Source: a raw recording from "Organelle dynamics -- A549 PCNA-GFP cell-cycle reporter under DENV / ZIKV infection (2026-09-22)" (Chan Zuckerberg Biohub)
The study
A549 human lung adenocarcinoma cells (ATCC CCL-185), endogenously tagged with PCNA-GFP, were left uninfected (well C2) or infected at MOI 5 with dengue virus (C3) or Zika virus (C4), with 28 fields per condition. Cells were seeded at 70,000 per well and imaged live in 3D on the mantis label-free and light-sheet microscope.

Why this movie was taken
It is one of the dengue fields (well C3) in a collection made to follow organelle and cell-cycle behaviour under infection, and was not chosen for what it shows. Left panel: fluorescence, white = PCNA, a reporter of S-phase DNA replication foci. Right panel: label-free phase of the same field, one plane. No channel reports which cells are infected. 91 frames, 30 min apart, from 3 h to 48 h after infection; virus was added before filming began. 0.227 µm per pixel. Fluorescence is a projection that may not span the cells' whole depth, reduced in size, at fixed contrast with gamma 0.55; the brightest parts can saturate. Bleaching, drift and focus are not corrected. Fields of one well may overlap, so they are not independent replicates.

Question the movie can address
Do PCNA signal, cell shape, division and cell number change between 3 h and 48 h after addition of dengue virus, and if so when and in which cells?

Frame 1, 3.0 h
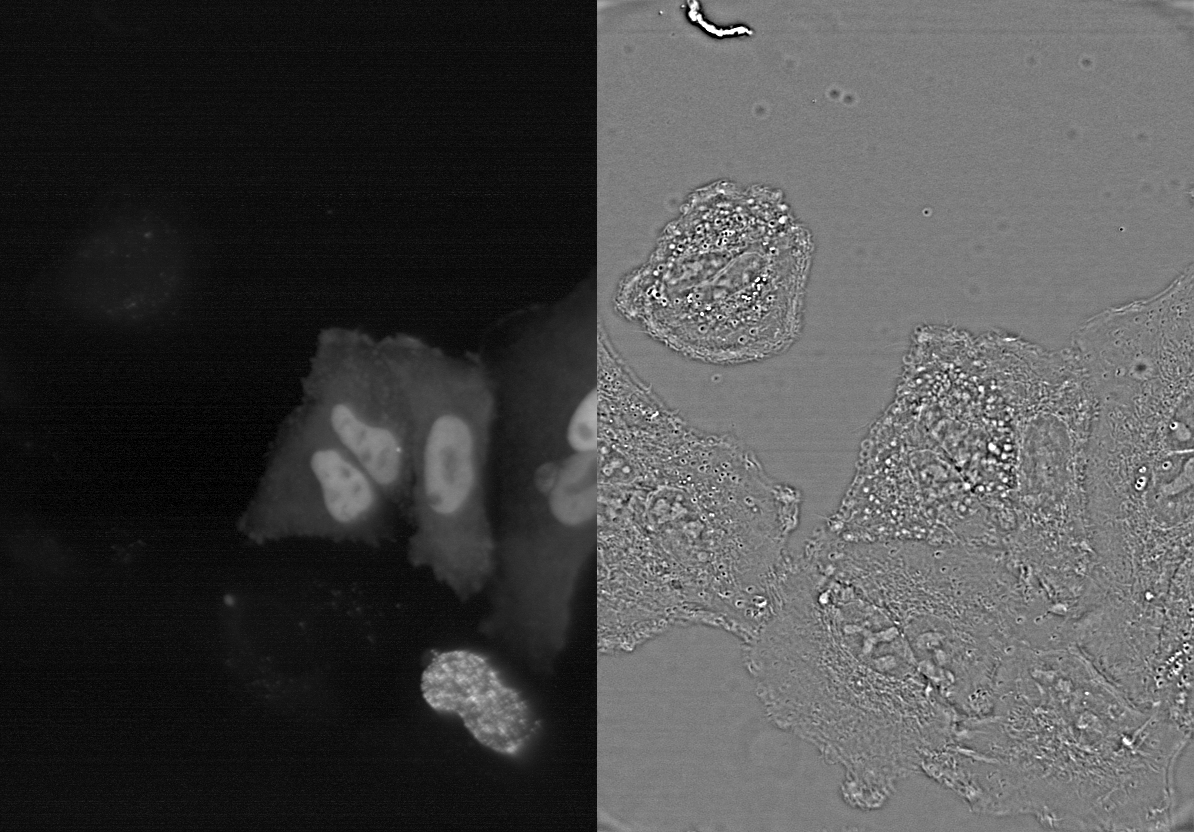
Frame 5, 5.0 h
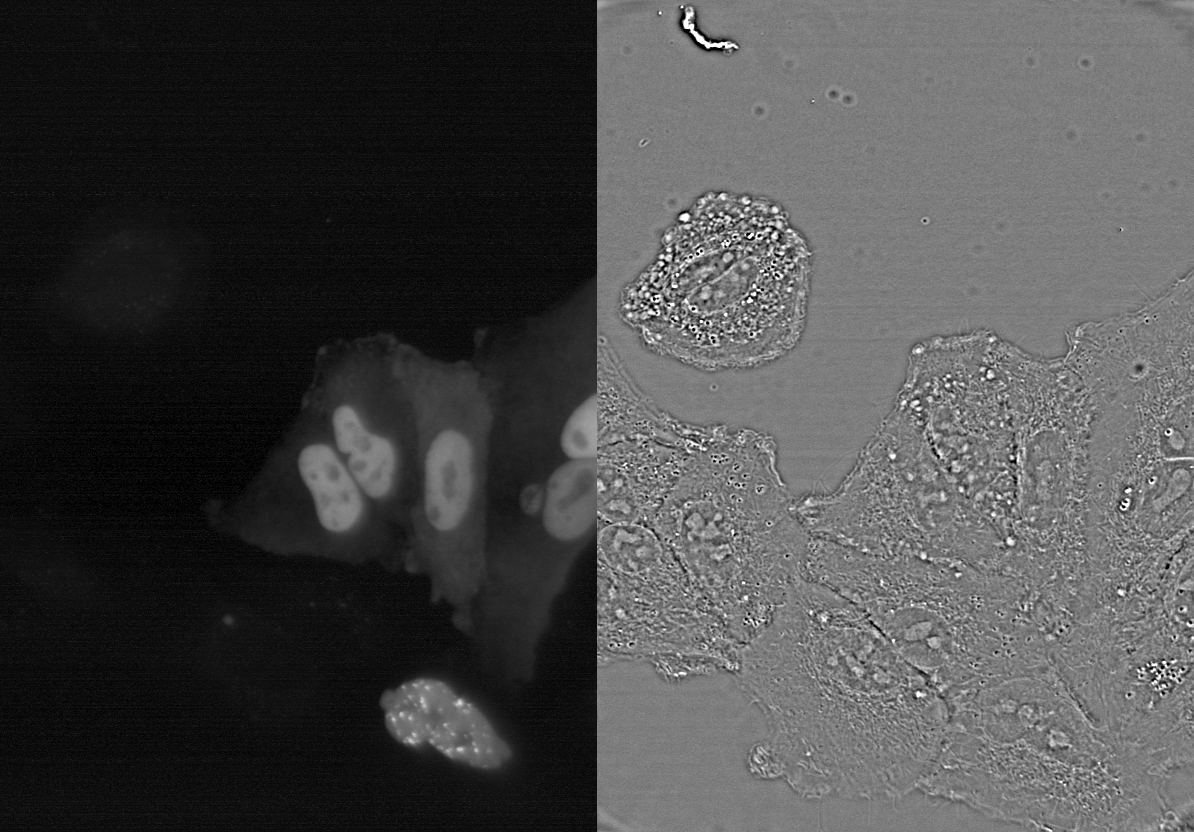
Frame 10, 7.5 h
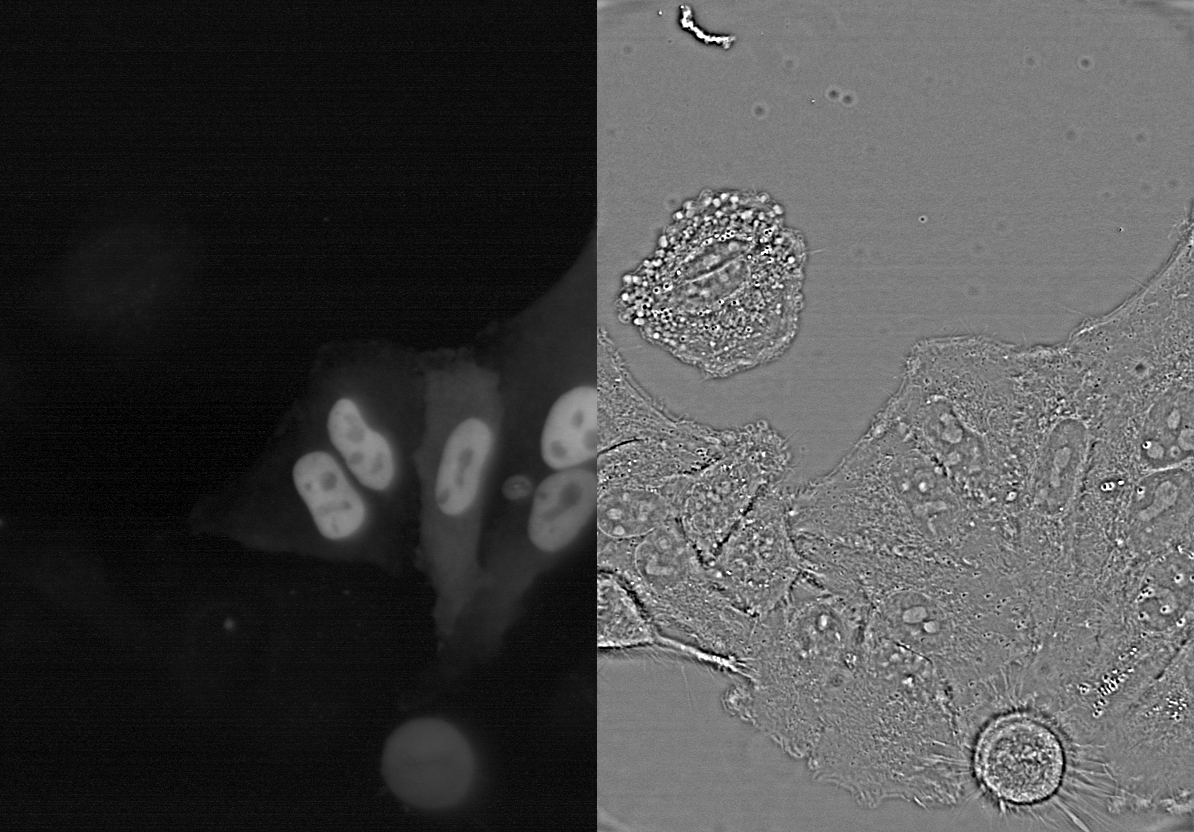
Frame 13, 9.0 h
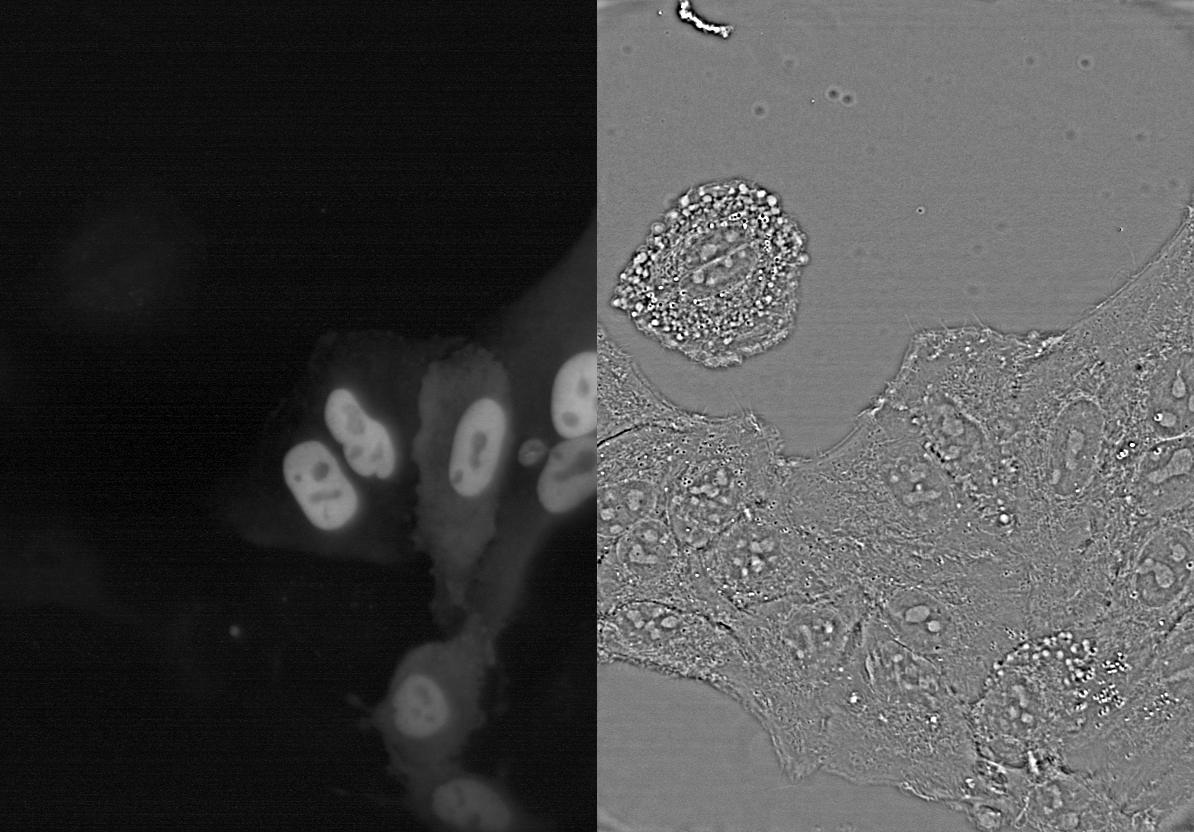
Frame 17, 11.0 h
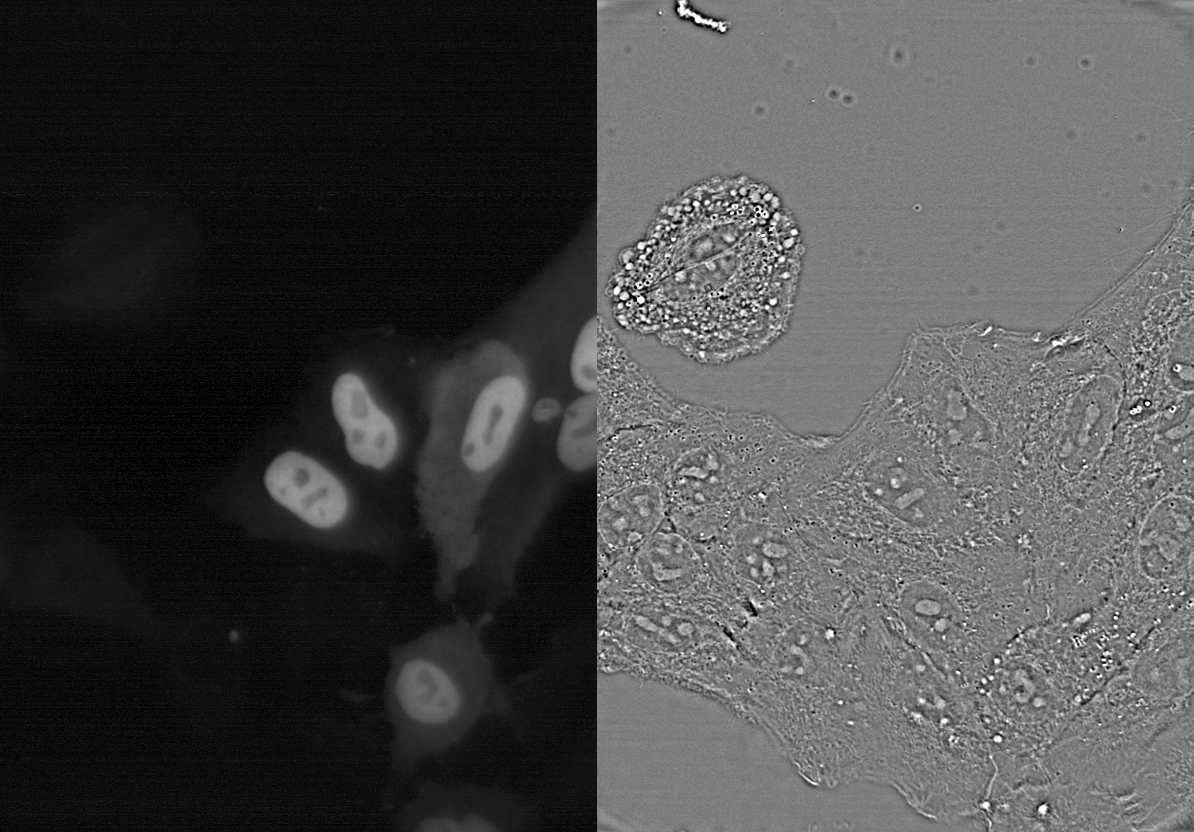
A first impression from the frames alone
Cell fate tracks PCNA-GFP level: most labelled cells die or stop cycling, while barely labelled neighbours keep dividing. Seen: after the 8 h division, no clearly PCNA-bright cell is resolved dividing. The followed daughter dies at about 22 h, the elongated cell at 27 h, an edge cell at 29.5 h, another edge cell at 41.5 h and one of the pair from 42 h. Only the other paired cell stays intact to 48 h. Most divisions up to 31 h are in barely labelled cells, though some of those cells die too. Inference: the tagged subpopulation may be more sensitive to light, altered by the tag, clonally different or more permissive to virus. This would confound reading PCNA-positive cells as typical of the well. Numbers are small and dim cells are harder to follow.

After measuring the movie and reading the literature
Dengue-well cells with the PCNA glow mostly die
In three fields of one dengue-treated well, about 18 of 21 cells with a brightly glowing PCNA tag died by 48 hours against about 29 of 99 barely glowing neighbours, but why is untested because nothing in the movies shows which cells were infected.

What is missing comes first: no infection stain, no fluorescence-free arm, no blinded recount, and one well per condition. The cause of the difference is therefore untested.

The field holds cells with a nucleus full of PCNA-GFP and cells that barely glow. In 24 dim nuclei picked across three dengue fields, nuclear signal is no higher than cytoplasm and about 100-fold below 13 picked bright nuclei. Normal PCNA variation is about two-fold (PMC5464964), and dim cells divide, so most dim cells probably lack a working tag. That is inference: extremes were picked, and weakly green cells were not sampled.

The listed deaths in the main movie are real. Five of six resolvable bright cells die between 22 and 42 h. About 7 of 19 dim cells die too, so this movie alone does not establish the contrast (p = 0.07). Two other dengue fields point the same way, about 9/10 against 9/44 and 4/5 against 13/36, the last not significant alone. Together, about 18 of 21 bright and 29 of 99 dim cells die. Doubling dim deaths still leaves a difference (p = 0.024), but sisters are not independent and the counts are unblinded.

The division claim is narrower than first written. At least six bright divisions occur at 11-20 h in the other two dengue fields. None was recognised later, though few bright cells remained and one rounded cell at 25 h is unresolved. The main-movie pair entered S phase at about 13.5 h and neither cell was then seen to divide. With n = 2 this is an example, although reduced mitotic proteins in dengue-infected A549 make it plausible (PMC3966871).

Uninfected fields make simple light or tag toxicity unlikely: tagged cells divide and tagged area grows in 2 of 2, if illumination was equal. Individual fates were not counted there. Thresholded GFP falls 3.9 to 8.4-fold in 3 of 3 dengue fields and 10-fold in 1 of 1 Zika field. Against this, unthresholded totals in dengue fall only 2.0 to 3.9-fold, main-movie GFP area is flat after 33 h, and one uninfected field declines late. Projection could exaggerate the GFP fall, since rounded cells may leave its depth; it could not create the deaths seen in phase, which is one plane and may hide some.

A clonal difference in response to virus is the leading reading (0.5). Light stress combined with infection and undercounted dim deaths remain serious rivals. No paper found reports this. The useful point is a caution: bright PCNA cells may not represent this dengue well. Sorting the archive's tracked nuclei by label in all 84 fields would test it.

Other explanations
1. Undercounting of dim deaths or biased tracing. About 0.2. For: unblinded, dim cells hard to follow, GFP makes bright deaths conspicuous. Against: doubling dim deaths still leaves p = 0.024.

2. Light or tag stress acting together with virus. About 0.2. For: bright cells are the ones excited, and loss occurs in virus wells only. Against: no measurement here; a phase-only arm is required.

3. Light or tag toxicity alone. About 0.05. Against: tagged cells divide and tagged area grows in 2 of 2 uninfected fields, assuming equal illumination, which the record does not state.

4. Cell-cycle state sets the brightness. About 0.03. Against: dim cells divide without nuclear GFP above cytoplasm.

5. Projection, bleaching, focus or display. About 0.02 for the deaths, which are visible in phase. The size of the GFP fall is less secure, because rounded cells may rise out of the projection.

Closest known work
Nearest opened: PMC5464964 (passages), endogenous mRuby-PCNA as an all-in-one cell-cycle reporter. Same: reporter principle; PCNA rises only about 2-fold between mitoses, far below the gap between our picked classes. Differs: no virus and no comparison of tagged with untagged cell death in the passages read.

Opened: PMC3966871 (passages), proteomics of DENV-2-infected A549; PLK1 0.36, AURKA 0.42, CCNB1 0.48 of mock. Same: cell line and dengue; compatible with two cells not dividing after S phase. Differs: bulk, no single-cell fate, no tag.

Not opened (abstracts only): PMC3899331, time-lapse of Vpr-induced G2 arrest and apoptosis; PMC9093132, Zika and mitotic catastrophe in neural progenitors; PMC9682998, interferon protection of A549 between two respiratory viruses.

Left as new: unequal death of bright and dim cells within one dengue-treated reporter well. Flavivirus killing and cell-cycle effects in themselves are not new.

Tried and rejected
An automatic dead-cell detector from phase texture was rejected: it flagged living granular and bright cells in uninfected fields. Corpse GFP as a class label was rejected: two cells weakly green in life left GFP-positive bodies in C3_0175; both were counted as dim deaths. View_frames after the picture limit returned no images, so the second daughter, the rounded cell at 25 h and a finer recount stay unresolved. Zika was tested by GFP totals only.

